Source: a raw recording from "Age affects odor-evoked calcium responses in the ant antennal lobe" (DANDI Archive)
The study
The authors image calcium in the antennal lobe of living clonal raider ants (Ooceraea biroi) of about two weeks (nurse-like) or two months (forager-like), given five general odorants, two alarm pheromones or paraffin oil solvent, to ask whether odour coding differs with age.

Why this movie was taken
It is one of many recordings in that comparison, not chosen for what it shows. A 60-day-old worker receives 48% 3-hexanone, a general odorant, triggered from 2.4 to 7.4 s. GCaMP6s in Orco-positive olfactory sensory neurons reports calcium in their axons in the glomeruli (two-photon). Right antennal lobe; up is lateral, right anterior, though the picture may be rotated or mirrored. Top row: mean of 4 planes, 25-70 µm deep; bottom: 4 planes, 85-130 µm. Left: fluorescence, contrast set per row; right: dF/F against the first 3 volumes (dark grey none, brighter a rise, black a fall). 40 volumes, 1.21 s apart, 0 to 47.18 s; 0.385 µm per pixel. Only 8 of 33 planes are used, so some glomeruli are missed. Planes are aligned in x and y only; depth shifts can cause flicker or mottling, and bleaching slow dimming.

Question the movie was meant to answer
Does fluorescence in the antennal lobe change around the odour pulse, and if so where, when and for how long?

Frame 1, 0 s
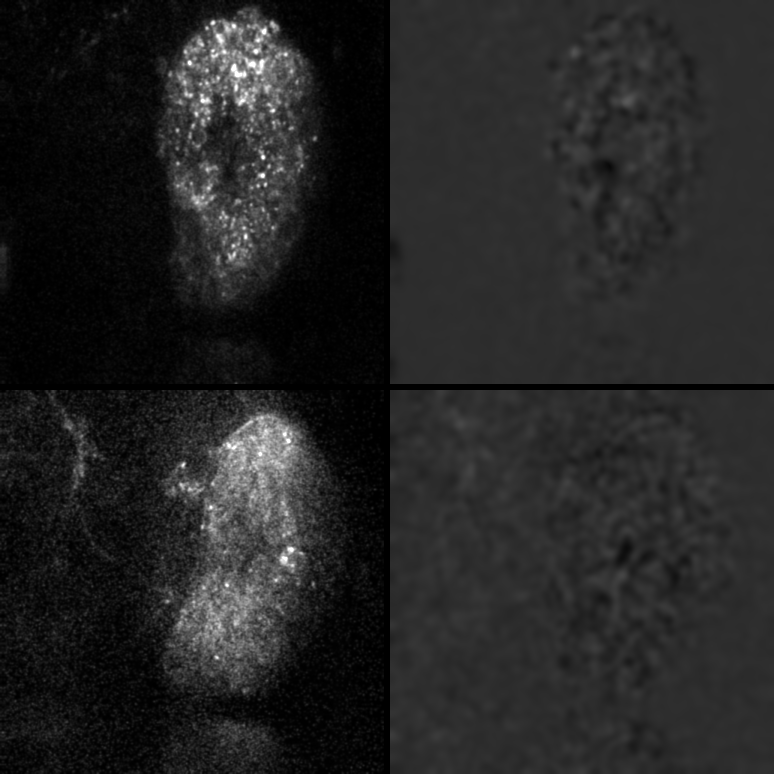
The antennal lobe is the ant's first olfactory relay. Sensory neurons in the antenna send axons here, and in insects generally those expressing the same odorant receptor converge on one glomerulus, where they contact local interneurons and projection neurons. Clonal raider ants have roughly 500 glomeruli. Orco is the co-receptor that forms odour-gated channels with the tuned receptors, so an effective odour depolarizes these neurons, and their spikes open calcium channels in the axon terminals. GCaMP6s reports that presynaptic calcium; the interneurons and projection neurons are unlabelled. The pulse of 3-hexanone, a ketone, will test which glomeruli receive active input in this 60-day-old worker, and for how long.

The lobe is now at rest, 2.4 s before the odour trigger. Resting fluorescence already outlines the axon-filled neuropil: punctate in the shallower planes, around a dim core probably poor in sensory terminals, and more diffuse in the deeper ones. Brightness here reflects indicator and axon density as well as calcium, so bright spots need not be active. The dF/F maps show only fine mottling, with no glomerulus-sized rise. Because this volume helps define the baseline, that flatness is partly built in and cannot exclude steady spontaneous firing.

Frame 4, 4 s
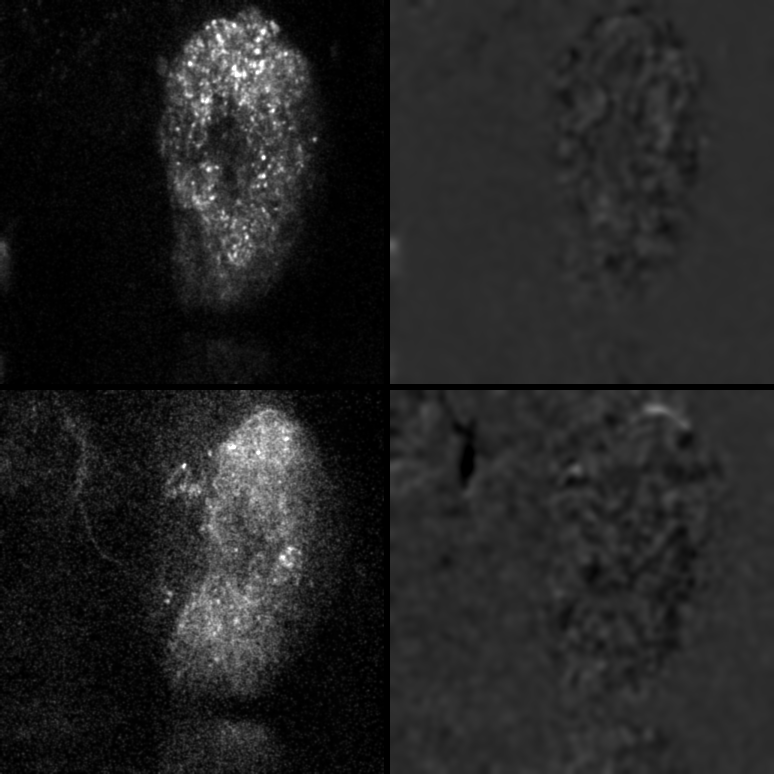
About 1.2 s after the trigger, the sensory axons show no convincing odour response: no glomerulus-sized patch of the lobe brightens in either depth range. The odour may still be travelling to the antenna, GCaMP6s may not yet have accumulated enough calcium signal, or the responding glomeruli may be weak or lie outside these planes.

What does change, abruptly in this volume, is probably the position of the tissue. In the deeper planes a thin process outside the lobe loses nearly half its fluorescence along part of its length, and a narrow crescent brightens along the lobe's lateral rim. Calcium entering terminals should fill a glomerulus rather than trace a border, so a small movement of the brain, partly in depth, fits better. In a second 3-hexanone recording from this ant the same process does not dim here and no crescent forms, so neither is a fixed part of the odour response. A real calcium fall in the process cannot be excluded. The slightly coarser mottling inside the lobe says little, because this is the first volume outside the baseline and would look noisier anyway. Whether the ant moved in reaction to the odour or by chance cannot be told from one volume.

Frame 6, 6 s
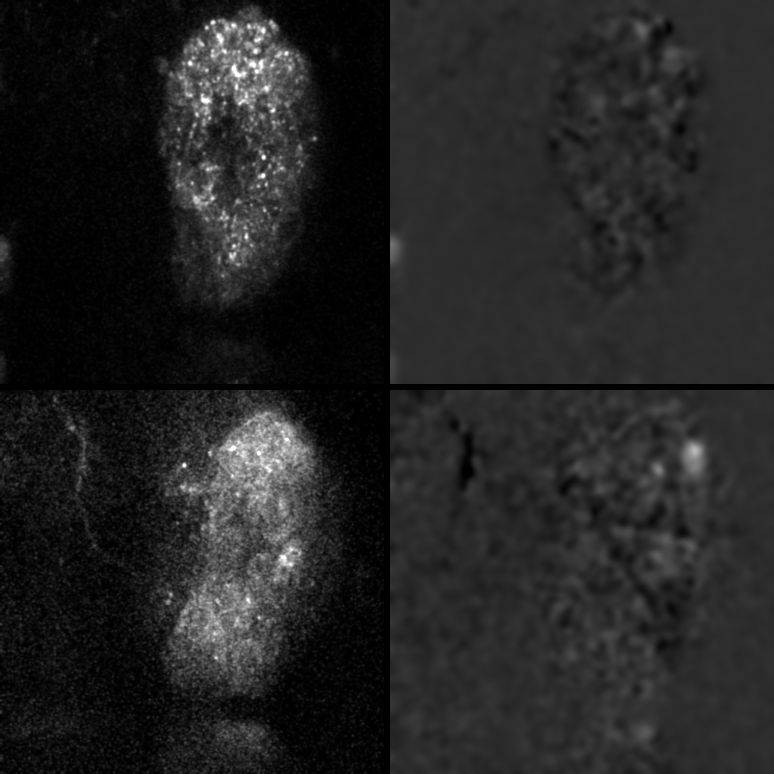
The first convincing odour response has begun: sensory axons in one compact, glomerulus-sized patch in the deeper planes, near the lobe's lateral-anterior border, are loading with calcium. The patch was barely detectable at 5 s and stands about 50% above rest at 6 s, some 3.6 s after the trigger, with the odour still on. A filled, rounded rise that builds in place is what terminals sharing one receptor should produce, so neurons with a receptor sensitive to 3-hexanone are probably firing. Odour travel and indicator build-up could explain the delay.

A smaller spot just medial to the patch starts at the same time and has risen by about 45%, well above its resting scatter of a few percent, so a second group of terminals, perhaps another glomerulus, probably receives input too. A wider rise of about 10% farther medially is still too faint to assign. In a second 3-hexanone recording from this ant, the patch and the spot both brighten in this same volume, which a chance movement should not reproduce. The shallower planes show nothing as distinct.

The rim crescent has faded while the outlying process remains dim, which supports tissue movement for those two structures.

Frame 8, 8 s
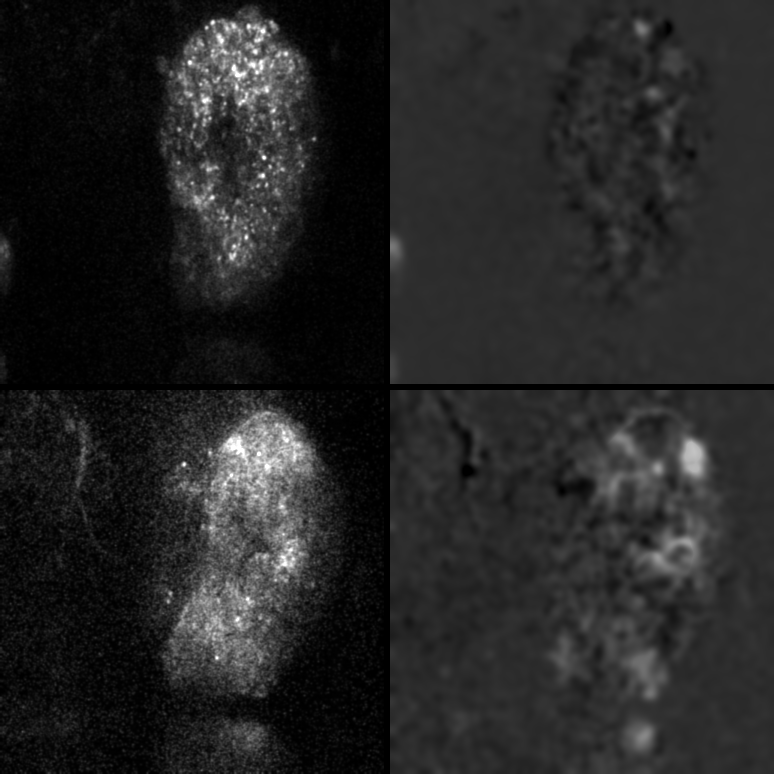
The sensory axons in the lateral-anterior glomerulus kept gaining calcium through the end of the pulse. Their compact patch reaches about 70% above rest at 7 s and nearly 90% at 8 s, with no sign of decay about 1 s after the odour trigger ended. Lingering odour, continued firing and slow GCaMP6s could each sustain it. The small neighbour just medial to it also keeps rising, to about 60%.

More terminals are now loading. Farther medially, the faint rise seen at 6 s has become a ring with a softer patch on its posterior side, about a third above rest, and a patch near the lobe's medial-anterior end has gained about 40%. All three climb step by step with the main glomerulus, and a second 3-hexanone recording from this ant shows them in the same places at the same time, so they are probably odour responses rather than shifting borders. A ring is plausible for receptor neuron input: in honeybees, stained receptor axons branch mainly in the outer part of a glomerulus (PMC4148592). Bright resting fluorescence in the centre may also hide a fractional rise there, or several small glomeruli may surround an inactive one.

Some tissue movement continues: a faint arc outlines the lateral end, the outlying process stays dim and a small area at the posterior edge darkens. A rounded spot just beyond the lobe's medial edge, up by about half, remains ambiguous. The shallower planes still show only small, weak rises.

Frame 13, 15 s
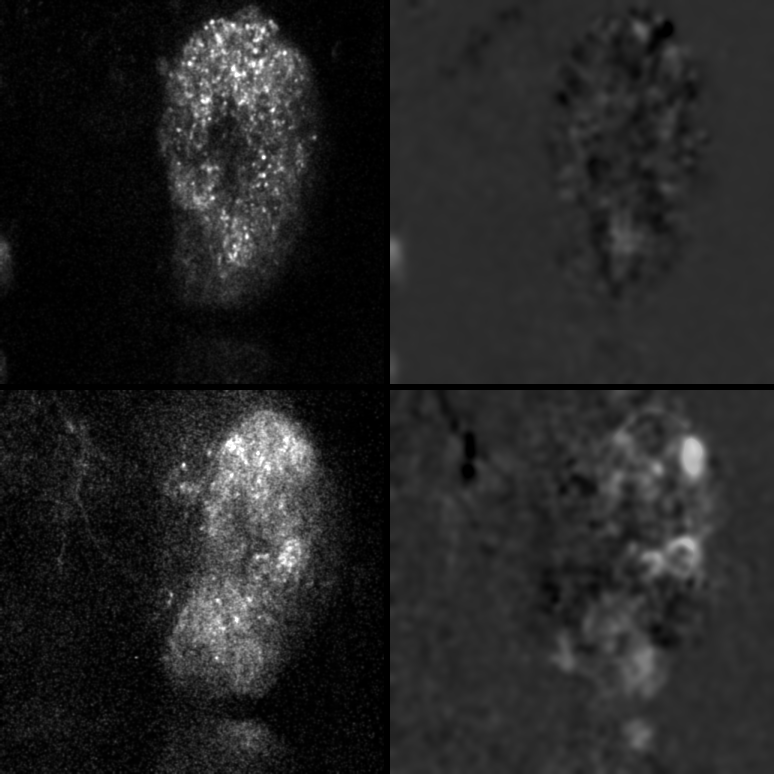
The sensory axons in the lateral-anterior glomerulus reach their highest calcium after the odour trigger has ended. Their patch climbs from almost 90% above rest at 8 s to about 115% at 12 s, then settles near 100% by 15 s, about 7 s after the trigger. GCaMP6s usually falls within a few seconds once firing stops, so slow indicator alone is a poor explanation. Odour lingering around the antenna or prolonged receptor neuron firing could sustain it; in flies, calcium in receptor axon terminals stays high through a long odour even though antennal firing adapts (PMC6581506).

The small neighbour, the ring and the medial-anterior patch follow a similar course, peaking between 10 and 12 s and beginning to ease by 15 s. This shared rise and turn fits one odour stimulus reaching several glomeruli. The ring's centre has risen too, about half as much as its rim. The deeper lobe as a whole is about 10% brighter around 10 s, perhaps from weaker inputs or from active glomeruli just out of focus.

Tissue movement runs alongside. The outlying process has largely faded from the fluorescence while finer branches beside it became visible, as if the planes now cut a different depth, and the shallower planes gain a faint medial patch only from about 12 s, which fits drift better than odour. The spot beyond the medial edge has weakened.

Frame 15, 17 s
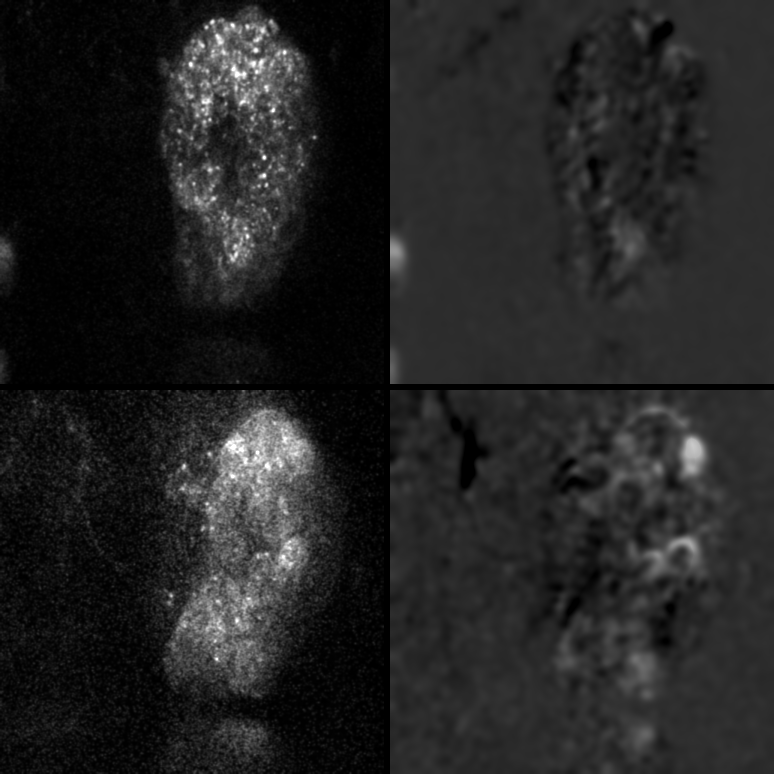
The sensory axons in the lateral-anterior glomerulus are beginning to clear calcium. Their patch falls to about 90% above rest at 16 s and 84% at 17 s, over a quarter below its 12 s peak and more than 9 s after the trigger ended, mainly by losing its medial side. Because the fall has continued through successive volumes, it is more likely a real decline, as receptor neuron firing or residual odour wanes, than one stray volume.

The other responding terminals turn down as well: the ring has lost about 40% of its peak, and the small neighbour and the medial-anterior patch are also well below theirs. Several separate places declining together supports a shared loss of odour input. The ring now shows mostly as its lateral rim, because its medial side and centre have faded most.

Tissue movement overlaps with this decline. Dark streaks appear along the lobe's posterior side, the mottling becomes streaked in both depth ranges, and the finer branches beside the outlying process blur and fade, so part of the loss at any one place may be displacement. The medial lobe's soft rise weakens and breaks up.

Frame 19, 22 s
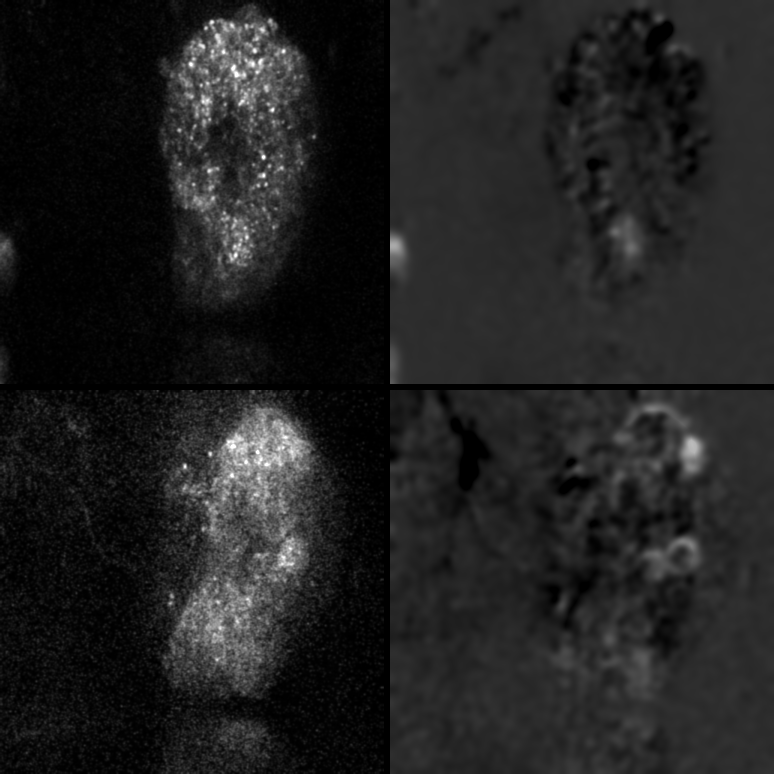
The sensory axons in the lateral-anterior glomerulus are clearly clearing calcium: their patch dims in every volume from 18 s and stands at about half its peak by 22 s, about 14 s after the trigger ended and 10 s after the peak. The fall is slower than GCaMP6s alone should impose, so receptor neuron firing is probably waning gradually, perhaps as residual odour clears or the receptors slowly deactivate. In flies, too, some odour-evoked calcium in receptor axon terminals outlasts the stimulus (PMC5960692).

The ring has fallen further still, to about 40% of its peak, and now shows mainly its lateral rim; the medial-anterior patch is down to about a third. Decline in step with the main glomerulus is what a shared odour input should leave. The spot beyond the medial edge has returned to rest.

The arc at the lobe's lateral end and the dark outlying process do not decay with them, as a lasting tissue shift would predict, and some shift may still contribute to the patch. The lobe interior darkens, perhaps through bleaching or drift. The shallower medial patch has grown to about 15% above rest while the odour responses fade, so drift remains its likelier cause.

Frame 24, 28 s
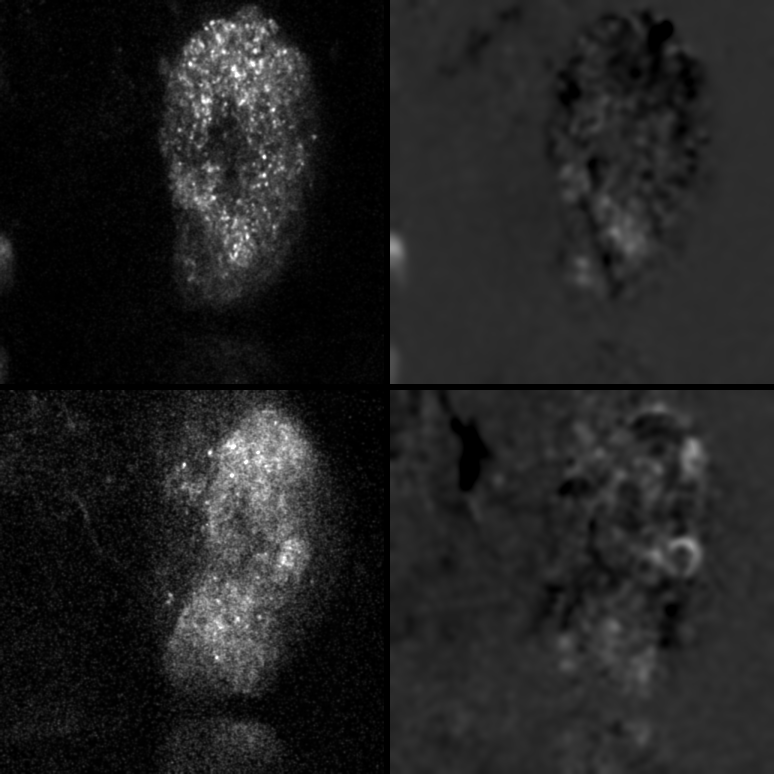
The sensory axons in the lateral-anterior glomerulus continue to clear calcium, but slowly. Their patch loses its bright core between 22 and 25 s and remains as a fainter, elongated rise at 28 s, with about a third of its peak signal left more than 20 s after the trigger ended. The terminals are therefore still some way from rest, probably because firing wanes slowly, with some residual tissue displacement possible.

The ring, which had already lost most of its signal by 22 s, now stops falling and hovers near that level, nearly closed again at 28 s. A real input would be expected to go on decaying, so this remainder, held mostly by the lateral rim, may be partly a displaced border left on top of the fading response.

The arc at the lobe's lateral end weakens, yet the outlying process stays dark, so the tissue has not simply returned to its starting position. The medial lobe's soft rise returns only faintly, and the shallower medial patch spreads beside a new dark streak; changes this late and uneven fit movement better than odour input.

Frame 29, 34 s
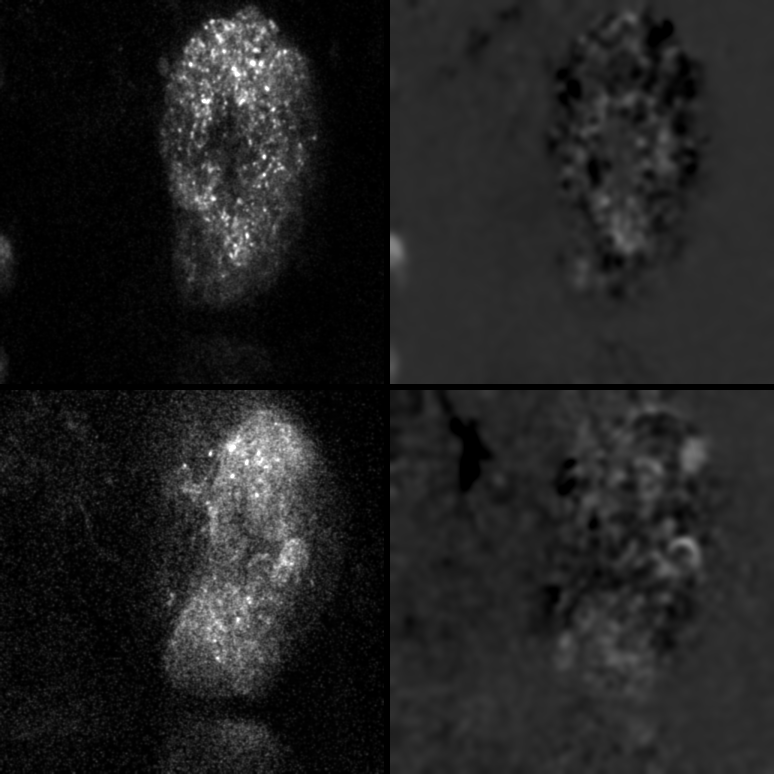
The sensory axons in the lateral-anterior glomerulus are still losing signal, now only gently. Their patch flickers up at 29 s, eases through 30 to 34 s and ends a little dimmer and rounder, with about a quarter of its peak left almost 27 s after the trigger ended. This continues the slow, roughly exponential fall that began after 12 s rather than settling on a fixed level. Weak continued firing could hold up the remainder, but so could a lasting tissue displacement; the still-dark outlying process makes displacement plausible.

The ring farther medially loses its medial-posterior side from 31 s and remains a weak arc at 34 s, drifting slightly lower. The medial lobe keeps only a slight, shifting rise, and the shallower medial patch persists while the dark streak beside it breaks up. The shallower lobe, which had dimmed by about 15% in the low twenties of seconds, has recovered roughly half of that loss. Bleaching does not reverse, so that dimming was mostly a depth shift. No new glomerulus-sized response appears, consistent with odour input having largely ended.

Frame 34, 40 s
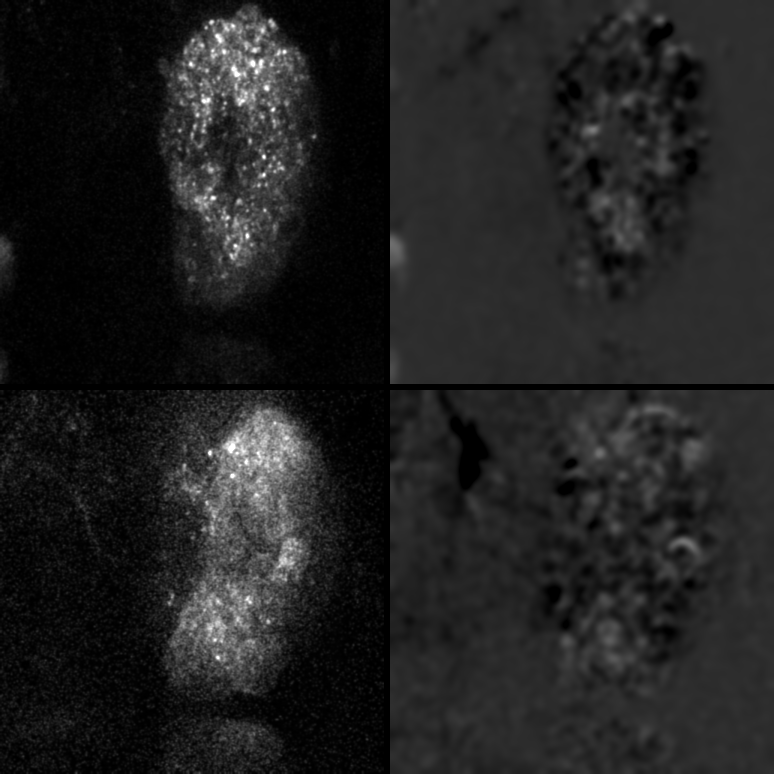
The sensory axons in the lateral-anterior glomerulus keep drifting toward rest, with flicker on top. Their patch holds about 20 to 30% above its starting level between 35 and 39 s and drops to about 17% at 40 s, roughly 32 s after the trigger ended and about a seventh of its peak. Single volumes rise and fall, so the 40 s drop alone does not show a new step of clearance.

The ring farther medially nearly closes at 39 s and thins to a faint arc at 40 s, falling together with the patch while the lobe around them also dims slightly. Two separate places dipping together with their surroundings points to a small movement or focus change more than to terminals changing their firing. The arc at the lobe's lateral end is clear at 35-36 s and again at 40 s, but it does not follow the patch closely enough to explain its flicker. The medial lobe's rise breaks into small loops, the shallower medial patch persists, and no new glomerulus fills, which suggests that little odour-driven input remains in these planes.

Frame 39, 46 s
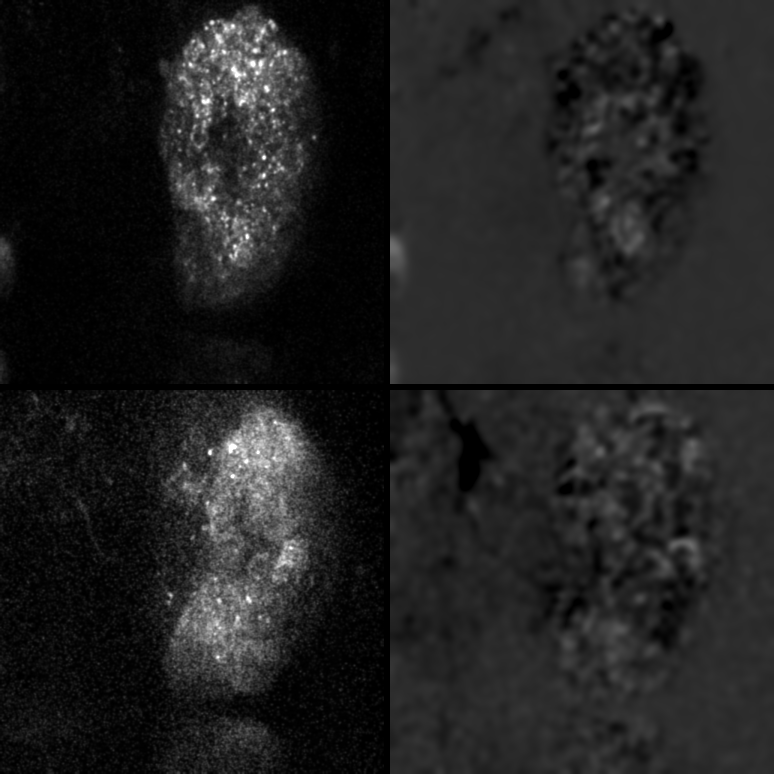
The sensory axons in the lateral-anterior glomerulus remain near rest, almost 39 s after the odour trigger ended. Their patch nearly vanishes at 41 s, returns as a compact spot about 20% above its starting level at 42 and 44 s, then dims and narrows by 46 s, so the faint 40 s signal was not the end of recovery.

The ring does the same, almost lost at 41 s and partly restored at 44 s, and the rest of the deeper lobe is at its dimmest at 41 s. A dip shared by the whole lobe, followed by partial recovery, fits a small movement or focus change rather than new bursts of firing in one glomerulus. What remains of the patch after allowing for that dimming still leaves room for a weak calcium rise.

The ring stays open, with a second curved line on its posterior side, and the outlying process stays dark; both fit some lasting displacement. The shallower medial patch persists without following the odour response, and its late onset still makes drift likelier than odour input. No new glomerulus fills at this stage.

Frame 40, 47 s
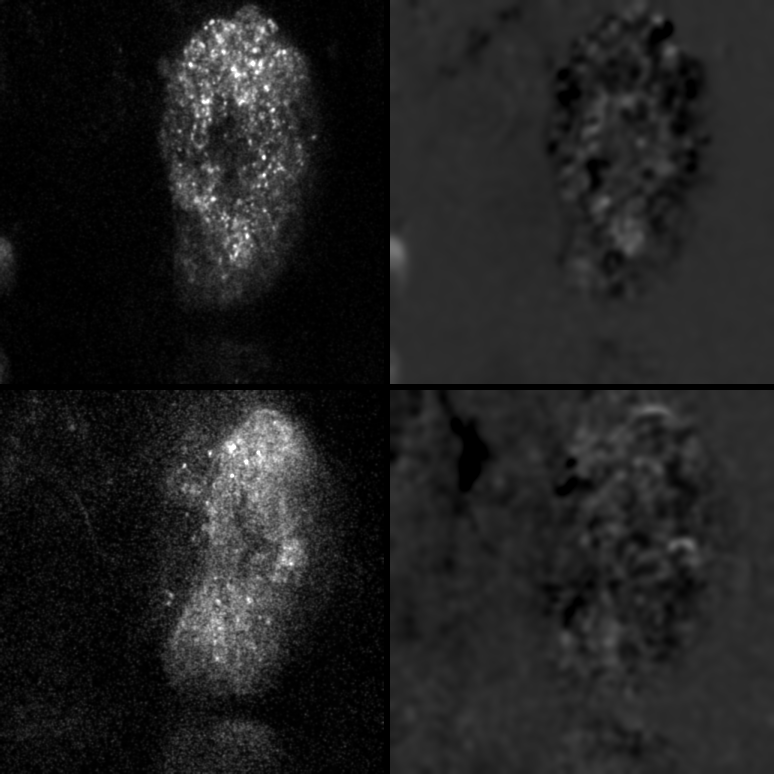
The sensory axons in the lateral-anterior glomerulus end the recording at or near rest. Their patch, still a narrow spot at 46 s, is barely separable from the mottling at 47 s, almost 40 s after the odour trigger ended. It vanished similarly at 41 s and returned, and the ring and the surrounding lobe dim with it again, so movement probably contributes and this single drop does not date full recovery. The ring is reduced to its lateral arc, the medial lobe's rise has gone, and the outlying process stays dark, while the shallower medial patch persists.

Over the whole recording, 3-hexanone evoked its strongest input in one lateral-anterior glomerulus: calcium rose from about 5-6 s, peaked near 12 s, halved by 22 s and was down to a third by 28 s. A small neighbour, the ring farther medially and a medial-anterior patch rose and fell with it more weakly, and all four recur in a second 3-hexanone recording from this ant, so they are probably odour responses too. Prolonged receptor neuron firing or lingering odour could explain the duration. One ant, with most planes unseen, cannot say whether age shapes it.

